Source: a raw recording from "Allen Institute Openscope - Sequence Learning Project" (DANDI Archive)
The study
Head-fixed mice on a running wheel passively watch three 2 s natural movie clips (A, B, C) while four visual cortical areas are imaged at two depths each, before, during and after training on the fixed sequence A-B-C. It asks whether cortical neurons come to predict a learned sequence, and whether this is common to several areas.

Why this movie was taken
One of many recordings, not chosen for its content. Awake female Cux2-CreERT2;Camk2a-tTA;Ai93 mouse, two earlier training sessions; random clips and grey screen after 500 A-B-C repeats, 66 min into the session. Two-photon, anteromedial visual cortex (AM), 275 µm deep. GCaMP6f in upper-layer excitatory neurons brightens when a cell fires. Left: fluorescence. Right: same field, dF/F against each pixel's clip median, 0% black to +35% white; flickering speckle is noise. 142 frames, about 0.42 s apart (4 raw frames averaged), 0-59.26 s; 1.18 µm per pixel; motion-corrected, smoothed. Onsets (s; 2 s each): grey -1.2, 6.8, 16.8, 18.8, 26.8, 28.8, 30.8, 36.8, 40.8, 44.9, 48.9, 58.9; A 20.8, 34.8, 38.8, 42.8, 46.9, 50.9; B 12.8, 14.8, 22.8, 24.8, 56.9; C 0.8, 2.8, 4.8, 8.8, 10.8, 32.8, 52.9, 54.9. Running speed 0 throughout.

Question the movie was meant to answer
Which cells, if any, change brightness, when, and does this relate to the clips or grey screen?

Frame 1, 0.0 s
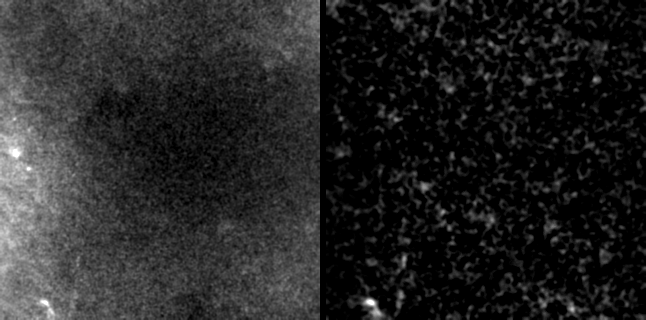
Excitatory neurons of layers 2/3 and 4 in the anteromedial visual area (AM) carry GCaMP6f here. When a neuron spikes, calcium enters through voltage-gated channels, binds the sensor and brightens it within about a tenth of a second, and the glow fades over several tenths as calcium is pumped out. AM receives input from primary visual cortex and other higher visual and association areas, and in other work its cells respond sparsely to movies and vary with arousal. After 500 A-B-C repeats, the shuffled clips and grey periods test whether firing follows the image, the learned order, or neither.

The mouse is stationary and has viewed grey for 1.2 s. Most of the tissue is quiet: at this depth few cell bodies stand out from a haze that is probably mixed neuropil and out-of-focus fluorescence, and dF/F is mostly speckle. One exception is a small, bright structure with a short tail near the lower left edge, already clearly above its own median, so its calcium is raised during grey; it could be a dendrite or a partly sectioned cell. The brightest spot on the left margin is also slightly raised, by about 6% over its median, so high resting fluorescence hides weak activity there. The dim central region may lie under a vessel or express little sensor.

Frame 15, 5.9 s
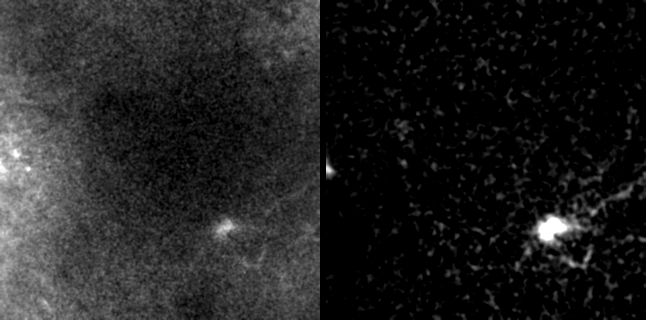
Several neurons fire at similar moments in successive presentations of clip C, so part of this activity probably follows the image, while other cells join only once. The tailed lower-left structure and the bright left-margin spot peak at 0.4 and 0.8 s, too early to be C responses, and fade as the first C plays.

A second cell beside that margin spot then flares at 1.3 s, 0.5 s into the first C, and again from 2.9 to 3.4 s, peaking 0.6 s into the second; a diffuse patch to its right brightens with it both times. Both stay silent in the third C, so any response is unreliable. Another spot at the very left edge rises about 1 s into the second C and more strongly at the same phase of the third.

A right-edge cell rises from 3.4 s, peaks at 4.6 s and declines through the third C's onset, nearly quiet by 5.9 s. A previously silent neuron, faintly raised at 5.5 s, brightens strongly by 5.9 s, 1.1 s into the third C. Thin processes light up with it, probably dendrites filled with calcium by back-propagating spikes, which suggests a burst. The stationary mouse rules out running as the trigger.

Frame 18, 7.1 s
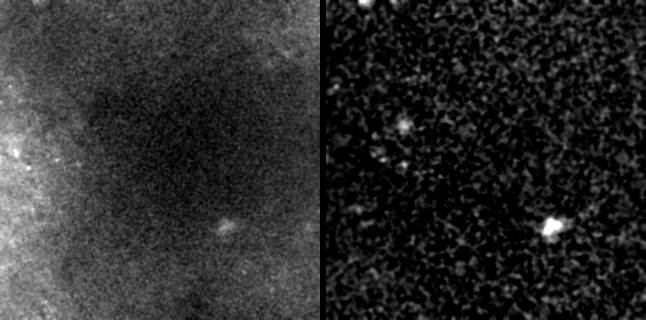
The neuron that burst during the third C holds its peak to 6.3 s and then recovers: its cell body dims to about half by 7.1 s, but stays well above baseline 0.3 s into grey. Because this decline began while C was still playing, the image's disappearance did not start it. The signal is probably mostly calcium being pumped out and slowly leaving the sensor, though a few further spikes could prolong it.

Its thin processes are largely lost in the noise by 6.3 s, while the soma is still at its peak. Thin dendrites have more membrane per volume and usually clear calcium faster, although a slight focus shift could also hide them. The left-edge spot active with it stays bright to 6.3 s, fades at 6.7 s and is gone by 7.1 s.

A small structure left of centre is clearest at 7.1 s, with fainter puncta nearby. It was already weakly raised from 5.5 s, well inside the third C, which argues against calling it an offset response.

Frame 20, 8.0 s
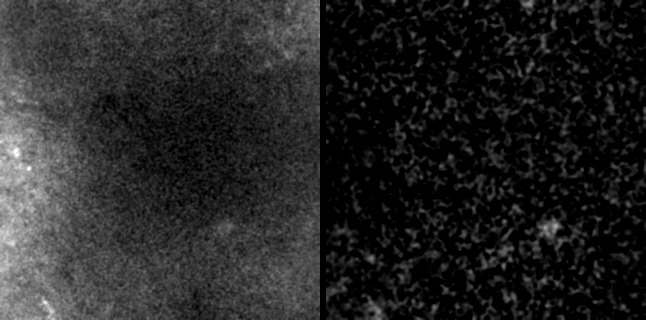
The neuron that burst during the third C is nearly back to rest: its soma dims steadily through 7.6 s and is only a faint patch by 8.0 s, 1.2 s into grey. This smooth fall, with no rebound, fits calcium clearance after firing has stopped and makes continued spiking in grey unlikely.

The weak structure left of centre falls to under half by 7.6 s and is at baseline by 8.0 s, and its neighbouring puncta are lost. Such a short, decaying signal could come from one or a few spikes; the field stays laterally in place, so sideways tissue movement is a poor explanation.

The tailed structure at lower left becomes distinct again at 8.0 s, with a modest dF/F rise. It was also raised 1.2 s into the previous grey, so it may prefer grey or act spontaneously; two sightings cannot decide. Its sharper outline with only a weak dF/F rise also leaves a focus shift possible. No other neuron clearly responds to grey.

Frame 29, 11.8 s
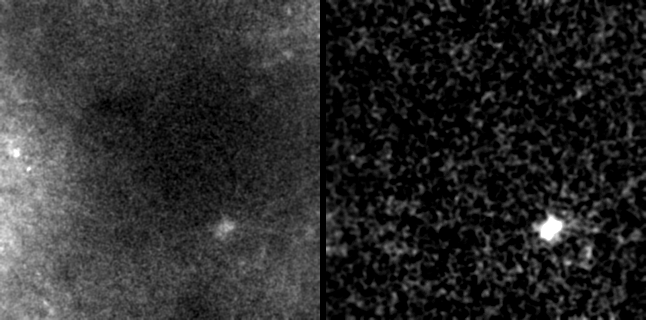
The neuron that burst during the third C fires strongly again, supporting a link to C but not a fixed point in the clip. Its soma returns to baseline by 9.2 s, is still quiet 1.3 s into the fourth C, then brightens sharply by 10.5 s, later in the clip than before. It falls to about half by 11.3 s and climbs past its earlier level by 11.8 s, 1.0 s into the fifth C. Clearance cannot produce that second rise, so these are two separate bursts. Repetition, an internal state change or chance clustering could explain them.

Early in the fourth C a compact upper-right spot and a diffuse area about 80 µm across brighten together, at 9.2 and 9.7 s, 0.4 to 0.9 s into the clip, then fade. The spread suggests neuropil sharing an input. The left-edge spot also rises at 9.7 s, 0.9 s into C, near its phase in the second and third C.

Another small cell toward the left margin is active from 10.1 s, peaks at 10.9 s and is near baseline by 11.8 s; its rise precedes the fifth C. The tailed lower-left structure fades by 8.4 s while grey persists, weakening the case for sustained grey preference.

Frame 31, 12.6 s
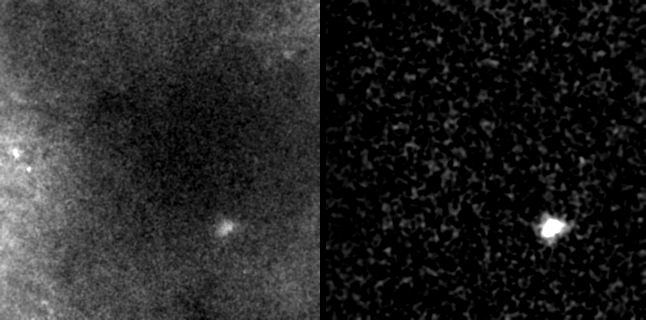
The neuron that burst during the third C fires again late in the fifth C, then starts to recover before the clip ends. Its soma brightens and its suprathreshold area grows from 11.8 to 12.2 s, 1.4 s into the clip. Passive clearance cannot raise calcium, so this supports new spikes on top of the earlier ones. By 12.6 s the area has shrunk, although the centre still exceeds the display ceiling, so firing has probably slowed or stopped. As in the third C, the fall begins before the image changes.

Its rises now fall in the second half of three C presentations, though at different phases, and none was seen in the first two. That fits a loose, unreliable preference for later C content, but spontaneous bursts remain possible.

A faint patch beside the soma is gone by 12.6 s and could be dendrite or neuropil. The bright left-margin spots show no clear dF/F rise, so activity is confined to essentially one cell.

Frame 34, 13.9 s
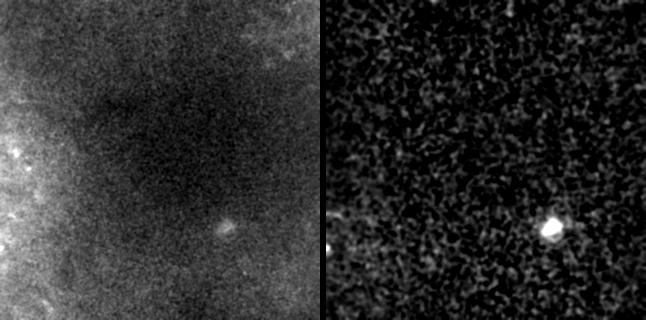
The neuron that burst during C stays active into clip B, so its calcium no longer tracks C alone. Its soma dims from 12.6 to 13.0 s as B begins, but the fall then stalls: the centre is as strong or slightly stronger at 13.4 and 13.9 s, 1.1 s into B. After the third C it faded steadily over a similar time, so clearance alone fits poorly here, and a few new spikes during B are probable. A larger calcium load that clears slowly could contribute. This weakens the idea that it prefers late C content and favours a bursting period that outlasts the clip.

A small structure on the lower left margin rises faintly at 13.4 s and strongly by 13.9 s, with a short process above it and a weak diffuse rise in the surrounding tissue. That could be a cell and neuropil responding to B, but a slight tissue shift at the edge is also possible. The second B will test it.

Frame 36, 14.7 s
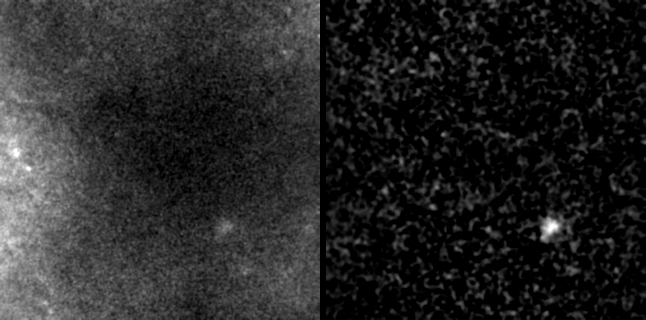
The neuron that burst during C is now recovering while B is still playing, so the probable extra spikes around 13.4 to 13.9 s did not continue. Its soma shrinks at 14.3 s, and by 14.7 s, 1.9 s into B, only its core stays near the display ceiling. This resembles the fade after the third C and fits calcium being pumped out after firing slows or stops. As before, the decline begins well before the clip changes, so it looks set by the cell's own burst ending or by something within the clip, not by the image's removal.

The lower-left margin structure falls to about half by 14.3 s and is at baseline by 14.7 s, a course that fits a brief burst followed by clearance. The fine structures nearby stay in place and equally sharp, so a focus shift is not needed to explain it. Its rise came 1.1 s into B, but it was over before the clip ended; one event cannot separate a B response from spontaneous firing.

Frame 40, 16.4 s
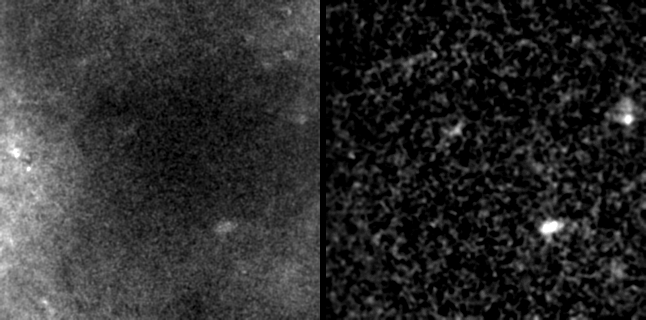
The neuron that burst during C recovers, then probably fires again late in the second B. Its soma is already much dimmer at 15.1 s, 0.3 s into this clip, and only faint patches remain at 15.6 and 16.0 s. By 16.4 s, 1.6 s into B, it exceeds the display ceiling, a jump that fits a fresh burst. At that phase of the first B it was dimming, so repeated bursting loosely tied to any image explains it better than a preference for C.

The whole field also brightens by about 2%, but fine structures keep their place and sharpness, so this is probably neuropil activity rather than a focus change. A right-edge spot with a diffuse halo and a small structure left of centre also appear at 16.4 s, so shared input could link the three.

A spot on the lower left margin is bright at 15.1 s. It lies roughly 12 to 18 µm below the one active in the first B, so it is probably a neighbour, and the earlier one does not repeat here. An upper-left spot is likewise brief, clear at 16.0 s, 1.2 s into B.

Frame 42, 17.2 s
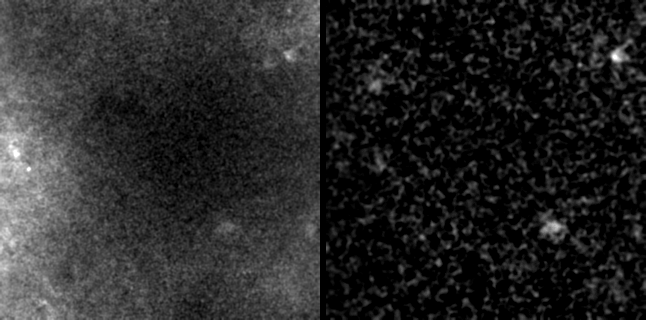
The neuron that burst during C is recovering as B gives way to grey, so the jump at 16.4 s was probably a short burst. Its soma still exceeds the display ceiling at 16.8 s, with a broader, rounder outline, but by 17.2 s, 0.4 s into grey, only a dim patch remains. This fall is quicker than after the third C, which suggests fewer spikes, though the change of outline keeps a focus shift in play. Because the drop spans the clip change, it cannot show whether losing the image mattered.

The right-edge spot fades in steps, weaker at 16.8 s and gone by 17.2 s, as expected of clearing calcium. The structure left of centre vanishes within one frame, so the two probably did not share a single time course.

A small upper-right structure, already faintly visible, brightens at 17.2 s. It may be a cell or dendrite responding to B's offset, but one frame cannot separate that from spontaneous firing or slight movement.

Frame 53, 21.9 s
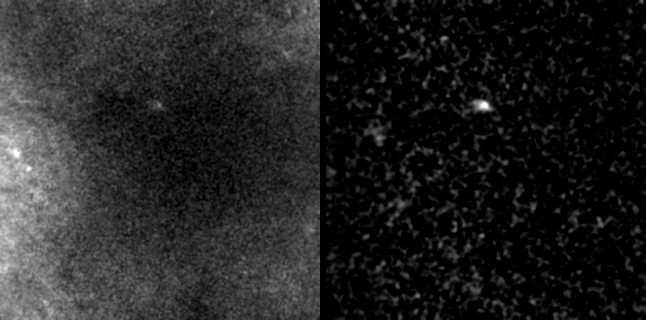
Most of the population falls quiet through four seconds of grey, then a new neuron fires strongly during clip A. The neuron that burst during C keeps clearing calcium, faint at 18.1 s and gone by 18.9 s, with no new burst. The upper-right structure is near baseline by 17.7 s, so it carried no sustained response to B's offset.

Two small structures brighten mid-grey. The right-edge one, at 18.9 s, sits where a cell fired through the second C, and the one left of centre, which strengthens from 18.9 to 19.3 s and fades by 20.2 s, sits where a cell peaked at the start of the fifth C. Both are therefore probably the same cells, active in grey as well as C. One grey simply follows another at 18.8 s, so these are probably spontaneous spikes.

The new cell is still silent 0.6 s into A but exceeds the display ceiling by 21.9 s, 1.1 s in. Its compact rise, without general brightening, fits a burst. It lies within the dim central region, so that tissue does contain sensor-expressing neurons. A fainter spot toward the left margin rises from 21.4 s, 0.6 s into A, so more than one cell may be responding.

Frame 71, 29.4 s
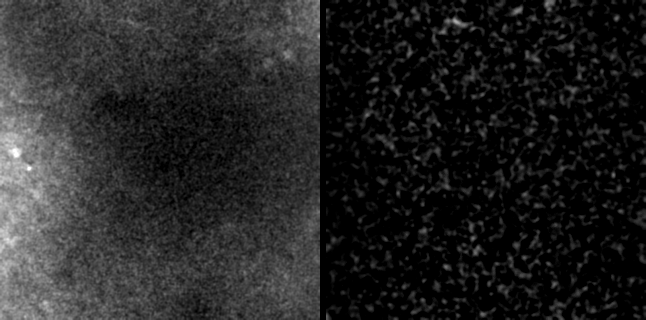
The new cell seen during A stays active through that clip, still raised at 22.3 s and back to baseline by 22.7 s, before B begins. Firing then passes to other neurons through two B clips and into grey.

An upper-left spot is raised at 23.1 s and quiet by 24.4 s; it matches the position of the spot that flashed in the second B. At 25.6 s, 0.8 s into the next B, two small structures rise weakly near the dim centre. One is ring-shaped, as expected of a soma whose nucleus excludes the sensor, lasts to 26.5 s, and sits where a structure lit up late in the second B. The other lies about 13 µm from the A-active cell, so it is probably a neighbour. The right-edge cell seen in the second C fires late in this B, peaking at 26.5 s.

A different right-edge cell, about 22 µm away, fires at 27.3 s, 0.5 s into grey, and the neuron that burst repeatedly during C and B fires weakly at 27.7 and 28.2 s. Both fade by 29.4 s. The edge cell could be responding to B's offset, but one event cannot show it; the burst-prone neuron is clearly not confined to the clips.

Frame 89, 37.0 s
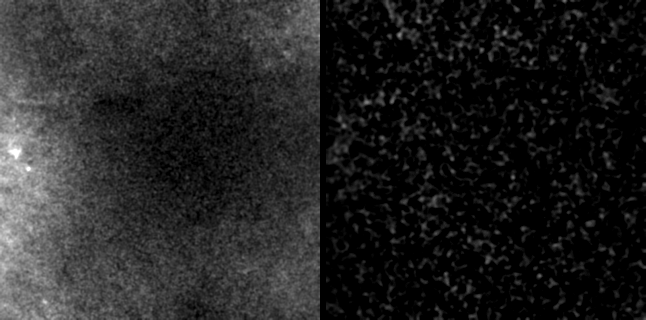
A local group of upper-right neurons becomes active in sequence during clip C, after four quieter seconds of grey. A diffuse rise roughly 80 to 100 µm across comes first, at 33.6 s, 0.8 s into C; a corner cell flares at 34.0 s; two compact structures follow at 34.5 s, with the diffuse rise again. All fade by 35.7 s. The diffuse area and one of the compact spots are those that brightened early in the fourth C, so this patch has now been active in two C presentations and no other clip or grey. The spread is probably neuropil calcium from axons and dendrites sharing input. The left-edge spot also fires again at 34.0 s, 1.2 s into C, close to its phase in three earlier C clips.

In grey, only a thin process with a bright bead lights up left of centre, at 31.9 s, probably a dendrite or axon firing spontaneously. A top-edge spot is raised at 33.2 s.

The cell that fired during the first A shows a small rise at 35.3 s, 0.5 s into this A, much weaker than before but above its noise. A right-hand spot and a lower-left spot also brighten briefly, at 35.7 and 36.1 s. At 37.0 s, 0.2 s into grey, the field is quiet.

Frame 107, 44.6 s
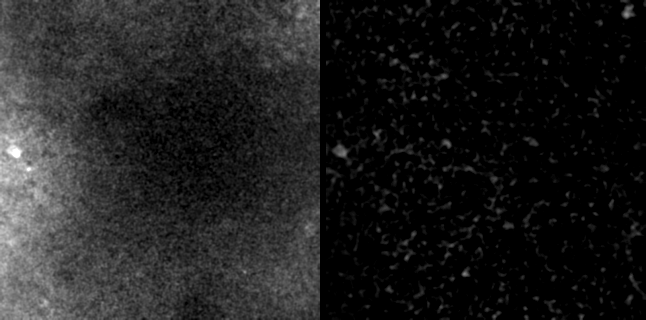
The central cell that fired in the first A fires again during clip A, joined by a second A-active structure. At 43.7 s, 0.9 s into the later A, the central cell rises clearly, though to about half its first level; in the A before, it shows only a marginal rise at 39.9 s. A compact structure left of and below centre is active in both clips, 0.7 to 1.1 s into the first and more strongly at 43.7 and 44.1 s, 0.9 to 1.3 s into the second, where it appears as two adjoining spots. Neither rises in the grey between. This timing favours an unreliable response to the middle of A over spontaneous firing.

The bright left-margin neuron fires during grey, at 38.2 s, 1.4 s into it, and falls back by 39.5 s, as expected of a short burst followed by clearance. It rises again, more weakly, from 44.1 to 44.6 s late in A; fine structures beside it keep their brightness and sharpness, so this is probably real activity. It therefore shows no exclusive preference for grey or A.

An upper-right corner cell brightens over 44.1 to 44.6 s. It lies about 27 µm from the corner cell active in C, so it is a different cell.

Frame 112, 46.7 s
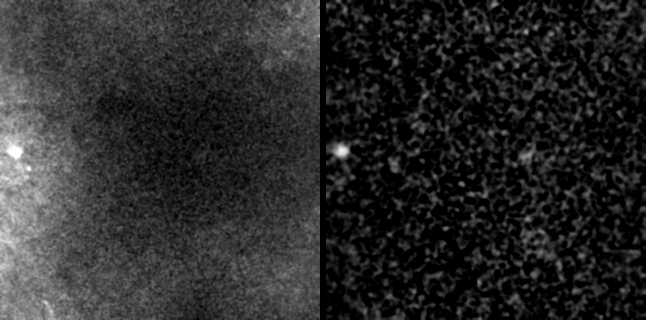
The bright left-margin neuron fires again late in grey. Its weak rise from the end of A fades by 45.4 s, then it climbs from 46.2 s to a peak at 46.7 s, 1.8 s into grey, while its small neighbour changes little, so fresh spikes fit better than a focus shift. It also fired late in the grey period between an earlier pair of A clips. That hints at a link to grey, but its activity near other clip changes keeps spontaneous firing as likely.

A compact structure left of centre flares at 45.0 s, just as A gives way to grey, and has mostly faded by 45.4 s. It occupies the same place as the structure that peaked just after the third C gave way to grey, so it may respond to a clip's offset; but there its rise began during C, and here the frame spans the change, so this is unproven.

A faint patch right of and below centre appears after 45.4 s, probably weak activity in a cell or neuropil, and a cell right of centre begins to rise at 46.7 s. The whole field recovers from about 4% below to 2% above its median over this interval while fine structures stay equally sharp, so this is probably shared neuropil activity.

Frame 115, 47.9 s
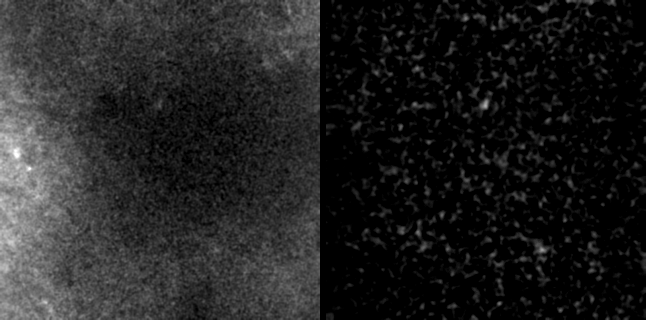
Activity passes through several neurons as grey gives way to A, each only briefly active. The left-margin neuron drops to about half its peak at 47.1 s, stays there at 47.5 s and is at baseline by 47.9 s, so its late-grey burst outlasts the image change by roughly 0.6 s and then clears.

A cell right of centre, raised before A, peaks at 47.1 s, shrinks to a small spot by 47.5 s and is then gone; its early start argues against a response to A. Below it, a second cell fires strongly at 47.5 s, 0.6 s into A, with a thin process above it, perhaps a dendrite, and is half as bright at 47.9 s. It lies where the diffuse patch was in grey, so that patch was probably weak activity of this cell or nearby neuropil. The upper-left spot seen in two B clips also flashes at 47.5 s, so it is not B-selective.

The central cell of earlier A clips rises again at 47.9 s, 1.0 s into A. Its position matches, and it also fired about 1 s into the first and fourth A, so an unreliable response to one part of A is now a reasonable reading. Whole-field fluorescence drops then, suggesting quieter neuropil.

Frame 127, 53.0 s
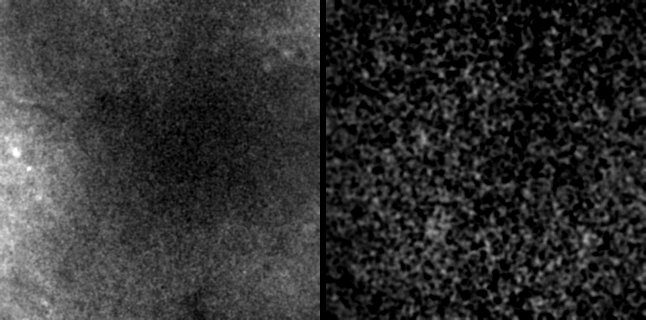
Most of AM stays quiet from late A through grey, then one neuron fires during the next A. The central cell is still raised at 48.3 s and gone by 48.8 s, still within A, so its activity was brief; in the next A it stays silent, so whatever preference it has is unreliable. A compact cell nearer the top edge brightens clearly at 52.1 s, 1.2 s into A, and is quiet by 53.0 s, which fits a short burst. The structure left of and below centre that was active in two earlier A clips shows a marginal rise at the same moment.

The left-margin neuron shows no dF/F rise at 49.6 or 50.4 s, weakening its link to late grey.

At 53.0 s fluorescence rises by about 4% across much of the field, with a local patch in the lower left, in the frame that spans C's onset. Fine structures keep their place and sharpness, so shared neuropil activity is likelier than a focus shift. The rise is too close to the onset, at this frame rate, to tell a fast C response from activity already under way.

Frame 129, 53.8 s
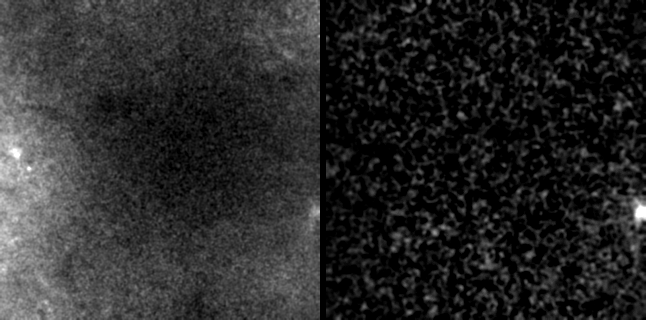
Two neurons fire one after the other early in clip C. The first, left of and below centre, exceeds the display ceiling at 53.4 s, 0.5 s into C, and is also visible as a compact soma in raw fluorescence. It sits where the local patch appeared at 53.0 s, so that patch was probably this cell starting to fire or its surrounding neuropil. Because that start falls in the frame spanning the onset, C may or may not have driven it. The soma is near baseline by 53.8 s, which suggests few spikes.

A right-edge neuron then fires strongly. A weak rise there at 53.4 s becomes a bright soma with short flanking processes, probably dendrites, at 53.8 s, 0.9 s into C. It is the edge cell that fired just after B gave way to grey, so it is not C-selective; the cell active through the second C lies about 22 µm away and is quiet here. Background dF/F falls as it brightens, so a general focus change cannot mimic this.

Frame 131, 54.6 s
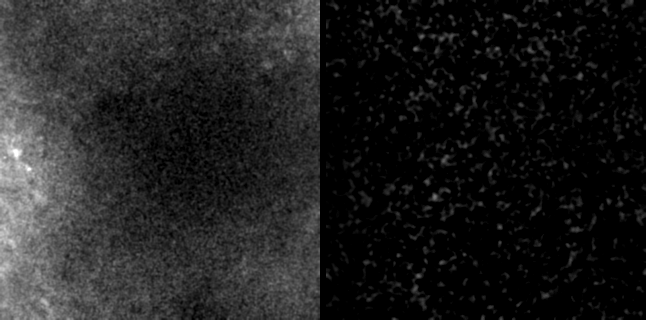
The right-edge neuron's activity ends while C is still playing, leaving AM with no clearly active cell. Its soma is softer and dimmer at 54.2 s, 1.3 s into C, and its flanking processes are already lost in the noise. By 54.6 s, 1.7 s in, it has almost merged with the background. This fits calcium clearing from a cell that has stopped firing, with thin processes emptying first, as in the neuron that burst during the third C. Measured against the tissue around it, the soma falls from 35% to 25% to about 6%, so a small residue remains and spikes need not have been cut off abruptly.

The whole field dims by about 2% in the last step, which hides that residue. Fine structures at the left margin keep their brightness and sharpness, so quieter neuropil explains the dimming better than a focus shift. This cell therefore gave one brief event, with no sustained C response.

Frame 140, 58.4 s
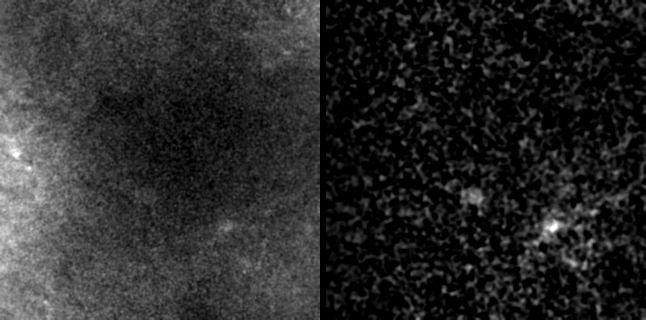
AM fires in brief, scattered events through the next C, then the neuron that burst earlier in the session becomes active late in B. The right-edge neuron shows no repeat 0.6, 1.0 or 1.4 s into this C, so its event in the previous C was not a reliable response. Instead, a top-edge cell brightens at 55.9 s, and at 56.3 s so does the left-margin cell that fired in the first two C clips, now 1.4 s in, later than before; both fade over about a second.

The upper-right corner cell seen late in an earlier A begins to rise at 56.3 to 56.7 s, before C ends, peaks at 57.2 s, 0.3 s into B, and is mostly gone by 58.0 s. B's onset did not start it. A structure left of centre flashes at 57.6 s, in B; it had earlier peaked beside two clip-to-grey changes, so it does not need an offset.

At 58.4 s, 1.5 s into B, the burst-prone neuron brightens at its former position. The streaks around it run where its processes lit up in the third C, so much of the diffuse rise is probably its own dendrites filling with calcium. A rounder, weaker soma nearby, hinted at 58.0 s, strengthens too.

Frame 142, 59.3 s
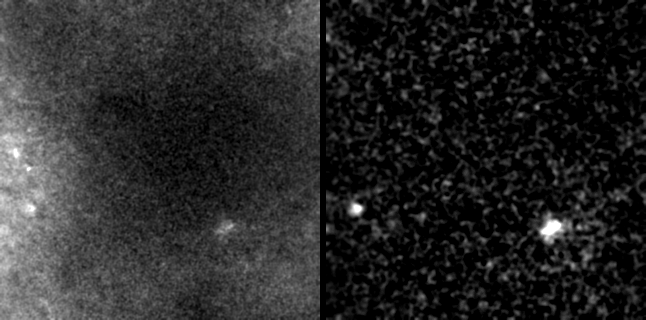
The burst-prone neuron keeps firing as B gives way to grey. Its soma brightens and its suprathreshold area grows from 58.4 to 58.8 s, still within B, and again by 59.3 s, 0.4 s into grey. Calcium is therefore still accumulating, probably from a continuing burst that the image's removal neither started nor promptly stopped. The rounder neighbouring soma weakens slightly at 58.8 s and is near baseline by 59.3 s, so any input the two shared was brief. Some diffuse signal remains around the bursting cell, as expected if it is partly its own dendrites.

A small lower-left structure flares at 59.3 s in fluorescence and dF/F, having been silent at 58.8 s. It could be spiking at B's offset, but the same spot also rose mid-A at 36.1 s, so it does not depend on that change.

Over this minute, AM shows sparse bursts in different neurons during every clip and grey. The most active cell follows no clip, but a few weaker cells do favour one: the central cell rose about 0.5 to 1.1 s into at least four of six A clips and never clearly elsewhere, a structure left of and below it did much the same, and the left-edge spot fired only around the middle of C, in four of eight. These responses are unreliable, and so few repeats leave their strength uncertain.

